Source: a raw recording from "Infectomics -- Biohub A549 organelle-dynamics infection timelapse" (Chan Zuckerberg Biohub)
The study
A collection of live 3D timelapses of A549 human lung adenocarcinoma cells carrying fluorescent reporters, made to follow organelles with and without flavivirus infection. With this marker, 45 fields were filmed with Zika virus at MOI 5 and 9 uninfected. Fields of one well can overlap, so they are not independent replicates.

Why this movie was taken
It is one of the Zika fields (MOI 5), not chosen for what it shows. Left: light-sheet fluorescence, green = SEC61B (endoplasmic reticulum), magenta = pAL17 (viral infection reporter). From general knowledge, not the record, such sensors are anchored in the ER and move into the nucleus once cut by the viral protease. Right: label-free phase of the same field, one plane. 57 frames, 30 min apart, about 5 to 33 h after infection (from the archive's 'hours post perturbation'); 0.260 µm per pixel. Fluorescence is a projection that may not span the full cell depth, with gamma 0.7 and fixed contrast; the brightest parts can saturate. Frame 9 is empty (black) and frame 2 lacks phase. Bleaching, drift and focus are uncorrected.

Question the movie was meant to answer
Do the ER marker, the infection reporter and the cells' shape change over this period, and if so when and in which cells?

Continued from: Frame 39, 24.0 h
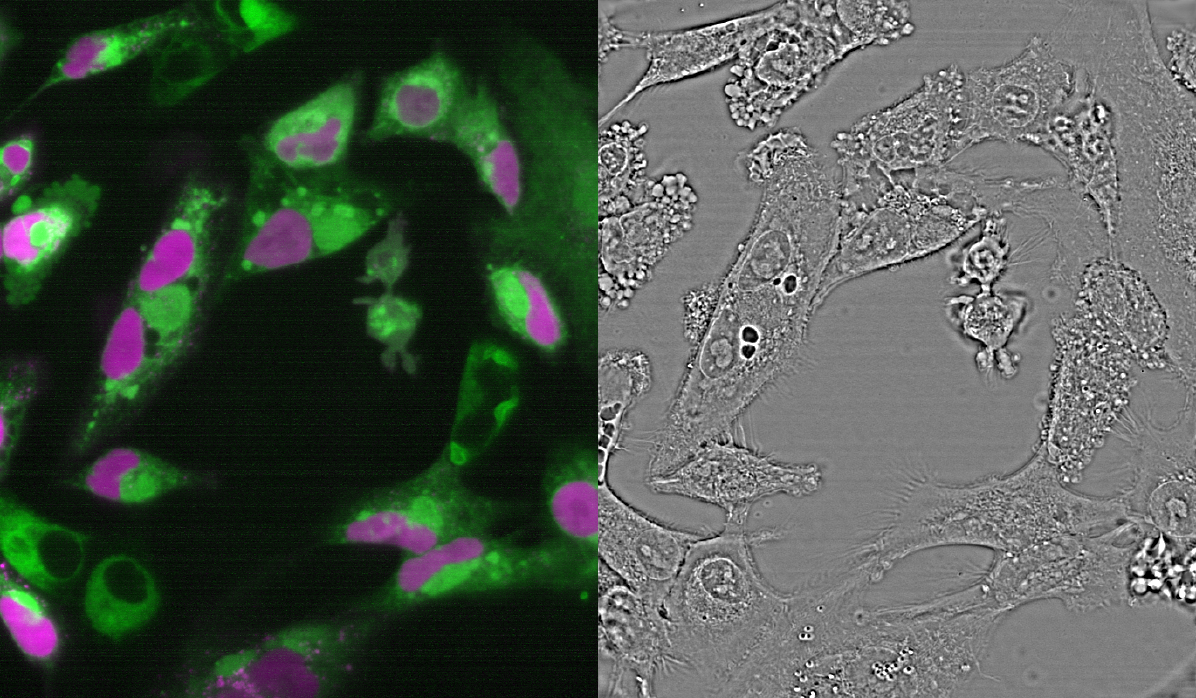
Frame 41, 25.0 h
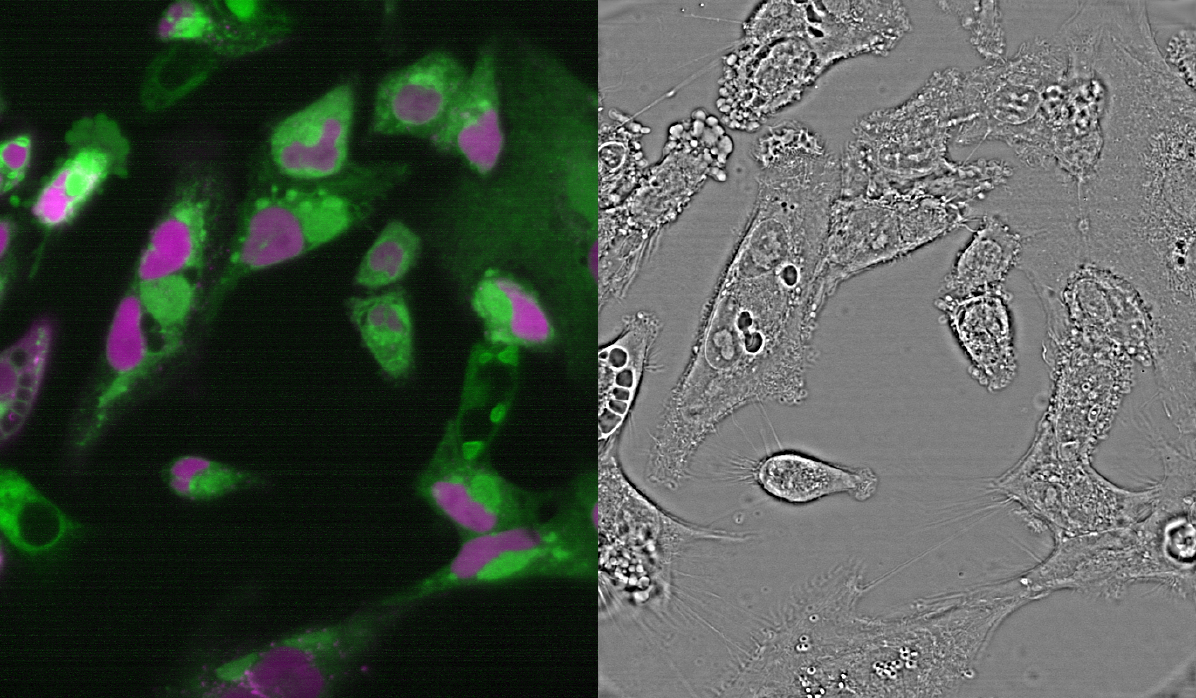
A strained cell contact gives way as a neighbour collapses, and the third division recovers normally. At 24.5 h the surviving right-hand daughter of the 14.5 h division is still tethered to the SEC61B-only pair. By 25 h the nearer of the pair no longer spreads there: it has pulled back across long retraction fibres into a blebbing, refractile body, with its SEC61B lost from view, while the tethered daughter has recoiled into a compact teardrop. Its nucleus folds more deeply around a persistent ER mass, so shape change again accentuates the notch. Apoptosis or detachment could explain the collapse.

The unequal daughters lose their blebs and spread by 24.5 h, and by 25 h pAL17 marks both nuclei, making an abnormal mitotic exit unlikely.

A sensor-positive cell moving in from the left is packed with large vacuoles bounded by pAL17- and SEC61B-bearing membrane or cytoplasm. Zika is known to drive massive ER-derived vacuolation ending in paraptosis-like death (PMC6971992), making it a strong candidate for viral injury, though swollen endosomes remain possible. Where its nucleus enters the field at 24.5 h, pAL17 is already about twelve times the cytoplasm.

The two-nucleus cell keeps its central ER mass and nuclear pAL17 excess, while its lower SEC61B bodies merge or rearrange into a streak, so they are not fixed structures.

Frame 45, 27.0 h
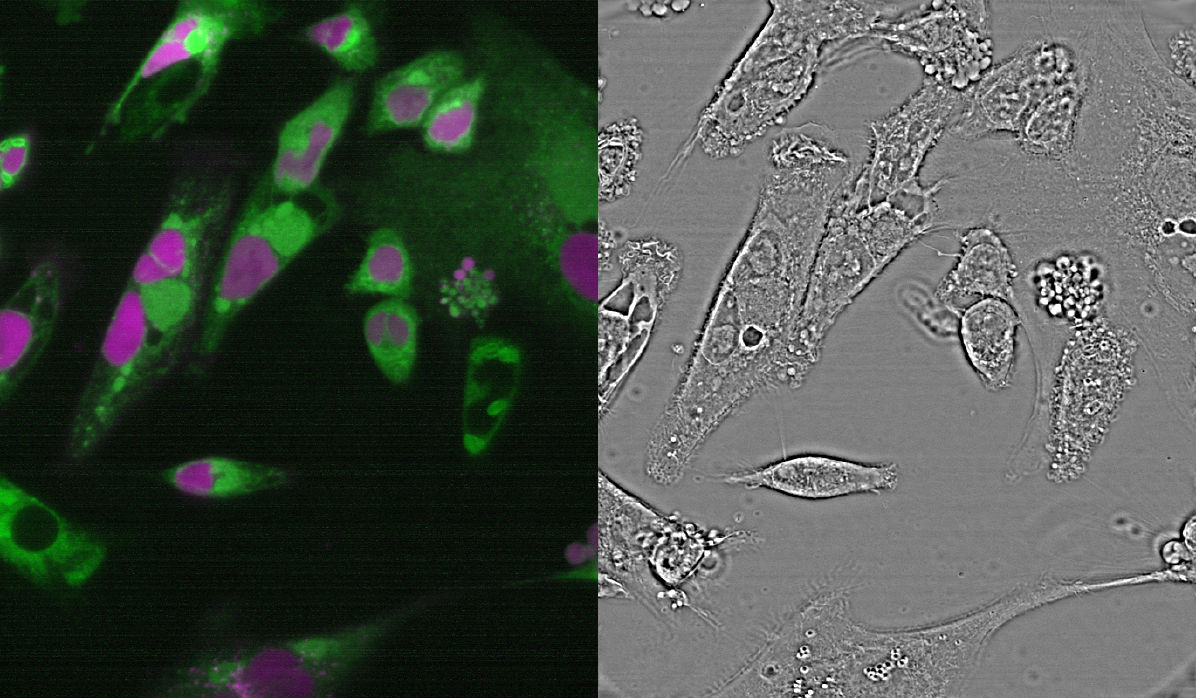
A sensor-positive cell probably dies by apoptosis: the one above the right-hand SEC61B-only cell is intact at 26 h, blebs apart by 26.5 h, and by 27 h is a cluster of refractile spheres, some richer in pAL17 and others in SEC61B. Viral injury is plausible: this daughter of the 22.5 h division had a dense ER mass and pAL17 more than tenfold enriched in its nucleus before it broke up. A cell near the lower right edge contracts, blebs and then leaves pAL17-bearing round bodies, possibly a second death. The collapsed SEC61B-only partner at the lower left stays a small, blebbing refractile body.

The vacuolated cell at the left keeps a nucleus far richer in pAL17 than its vacuole-filled cytoplasm. More of that nucleus comes into view as the cell moves inward, but its enrichment was already present at 24.5 h, so it marks a maintained state rather than a new release.

The two-nucleus cell's upper nucleus develops a deep cleft by 26 h while the central ER mass persists. In its neighbour, round SEC61B bodies largely consolidate with the ER mass, as merging ER clusters do in other flavivirus infections (PMC10754076). The teardrop cell respreads, and the recently divided central pair's nuclei brighten, fitting continued re-import.

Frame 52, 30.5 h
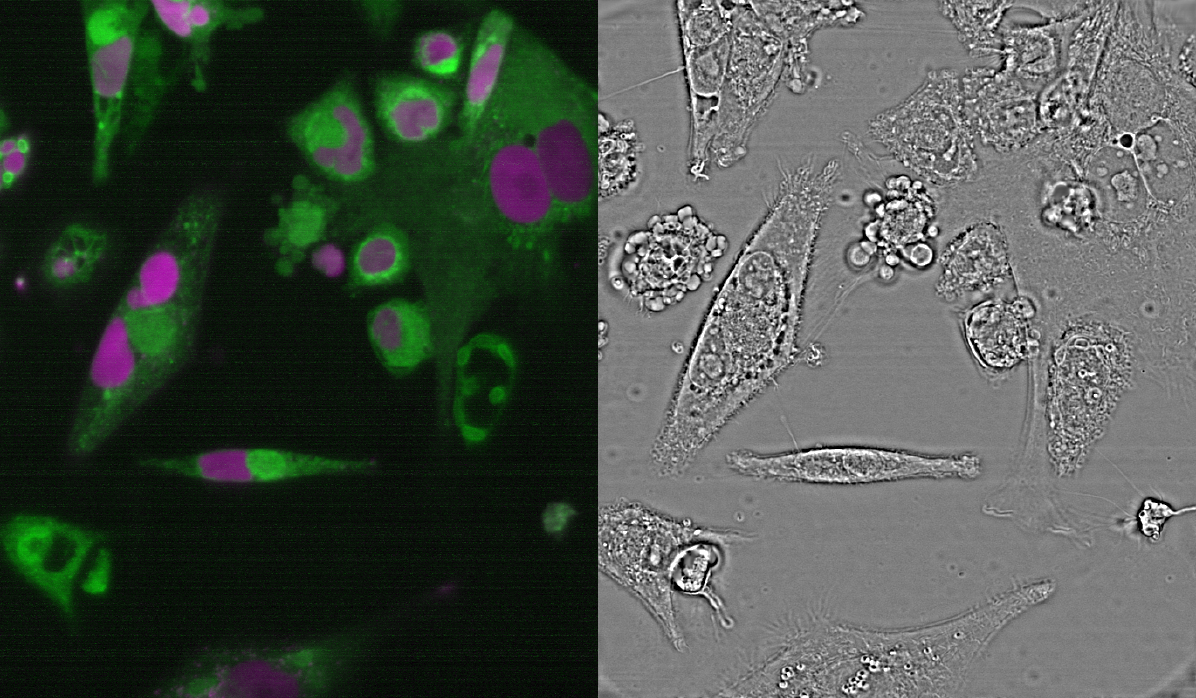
Cell death now reaches one of the best candidates for ER remodelling. The cell beside the two-nucleus cell holds its rounded SEC61B mass and an outlined nucleus through 30 h, then by 30.5 h collapses into blebs, its ER separating from a shrunken pAL17-bearing body that is probably the nucleus. Such abrupt breakup fits apoptosis; the preceding ER mass makes viral ER stress plausible. Its nuclear pAL17 stayed at eight to nine times the cytoplasm until the end, so enrichment preceded death by hours but gave no last-minute change.

The vacuolated cell declines more slowly. It detaches and rounds by 28 h, and its nucleus shrinks and then loses most pAL17 by 30.5 h, while vacuoles still partition the SEC61B. Progressive injury and leakage would explain this.

The two-nucleus cell keeps its ER mass and shrinks its large vacuole by 29.5 h, but a row of new small vacuoles lines one side by 30.5 h. Its nuclear pAL17 excess grows from about sixfold at 27 h to over tenfold, mainly because the cytoplasm dims. An upper-cluster cell shortens by 29 h, its nucleus curving around a newly compact ER mass that persists.

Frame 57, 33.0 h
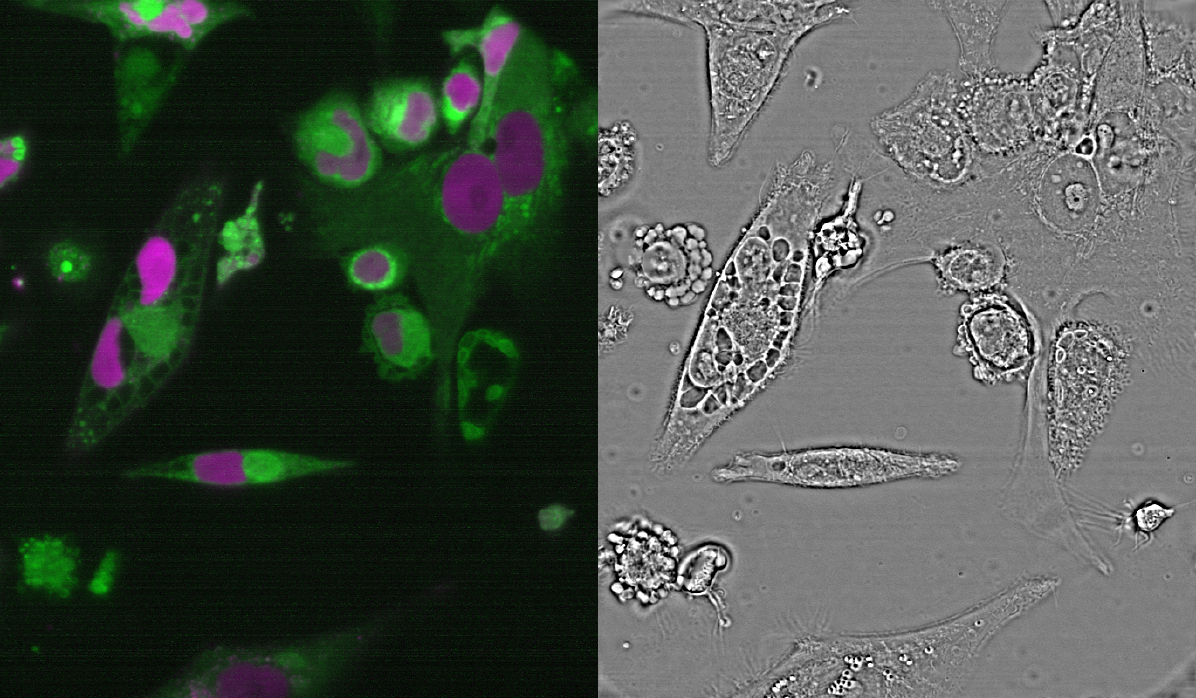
The two-nucleus cell now undergoes the massive vacuolation seen earlier in the left-hand cell. The small vacuoles of 30.5 h multiply by 31-31.5 h, then enlarge until they pack its cytoplasm at 33 h, leaving SEC61B in thin partitions while the central ER mass persists. Unlike its earlier reversible vacuoles, these keep expanding. Zika-driven, paraptosis-like ER swelling (PMC6971992) fits, although swollen endosomes remain possible. Its nuclei narrow and brighten modestly, so compaction and the emptied cytoplasm both add to the late pAL17 excess.

Its blebbing neighbour shrivels into a spiky refractile remnant, confirming death, and the left-hand vacuolated cell's SEC61B collapses to a central spot. The lower-left SEC61B-only cell stays spread until 32.5 h, then disintegrates into blebs by 33 h, probably by apoptosis. A rounded central cell also blebs but retains its nucleus and ER mass, so its fate is open.

Overall, nuclear pAL17 climbs in undivided cells from about 9 to 16 h, compact ER masses spread from about 18 h, and vacuolation and most deaths come from about 25 h. Three uninfected fields filmed in parallel show none of this sequence: their nuclei stay at or below cytoplasmic pAL17 in most cells, their ER stays spread and their cells multiply. Infection is therefore the likely cause, although one experiment cannot show which viral step acts.

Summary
The ER is these A549 cells' membrane-protein factory and, in other studies, Zika's replication site. SEC61B traces it, while pAL17 should move to the nucleus when viral protease cuts it. At 5 h the ER fills the cytoplasm and pAL17 is about equal in nucleus and cytoplasm. From about 9 h nuclear pAL17 climbs in undivided cells: in the right-hand cell of the low pair it goes from parity to about twice the cytoplasm at 9.5 h and about tenfold at 16 h, the nucleus itself nearly doubling in brightness without shrinking. Cells meanwhile migrate, and several divide (11.5, 14.5 and 21.5–24 h), mixing sensor into the cytoplasm before daughters re-import it. Compact ER masses appear in single cells from 8–10.5 h, become commoner from about 18 h, and often lie against indented nuclei. Tension or centrosomal clustering can contribute, since some nuclei re-rounded and some masses dispersed in mitosis. A first sensor-positive cell dies at 19.5–20 h; from about 25 h some cells vacuolate, while others bleb and die. By 33 h the two-nucleus cell is packed with vacuoles and few cells remain normally spread.

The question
Yes: all three change. The two-nucleus cell gives the clearest order because it never divides. Its nuclear pAL17 excess is absent at 5 h, about twofold at 12.5 h, threefold at 16 h and five- to sixfold at 20 h; its central ER mass forms at 19.5–20 h, and massive vacuolation builds from 30.5 to 33 h. Nuclear area stays steady until late, so compaction does not explain the rise. Three uninfected fields show no comparable lasting nuclear enrichment, ER masses or vacuolation, and their cells multiply, whereas two Zika fields from other wells repeat the changes. The sequence therefore fits infection, with protease activity preceding ER remodelling and injury. Cells differ: some form ER masses early, one SEC61B-only pair dies without sensor to report, and cells lacking pAL17 cannot show cleavage. The sensor's design is assumed, and cleavage was not measured directly.

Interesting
1. One nucleus of the two-nucleus cell loses pAL17 at 16 h while the other stays bright, then recovers by 18 h. Nucleoli stay faintly visible as its outline blurs, so tilt or ER overlap is likelier than envelope rupture and repair; confidence is low. An independent nuclear-localised reporter, a cGAS rupture marker and full-depth stacks would test it.

2. A compact ER mass disperses in mitosis (21 h), and a daughter packs a similar one by 23 h. In other cells flaviviruses concentrate ER beside the nucleus independently of microtubules (PMC10754076), so regathering could be viral rather than centrosomal. Centrosome and double-stranded RNA labelling, with microtubule depolymerisation, would separate the two.

3. Cells seem to end in two ways: slow vacuolation (left-hand cell from 25 h, two-nucleus cell at 30.5–33 h) or abrupt blebbing (19.5, 25, 26.5, 30.5 and 33 h). Both paraptosis-like death and apoptosis are reported for Zika (PMC6971992). I am confident of the different appearances, less of distinct pathways. Caspase reporters and inhibitors, and ER-lumen and endosome markers, in infected and uninfected cells, would distinguish them.

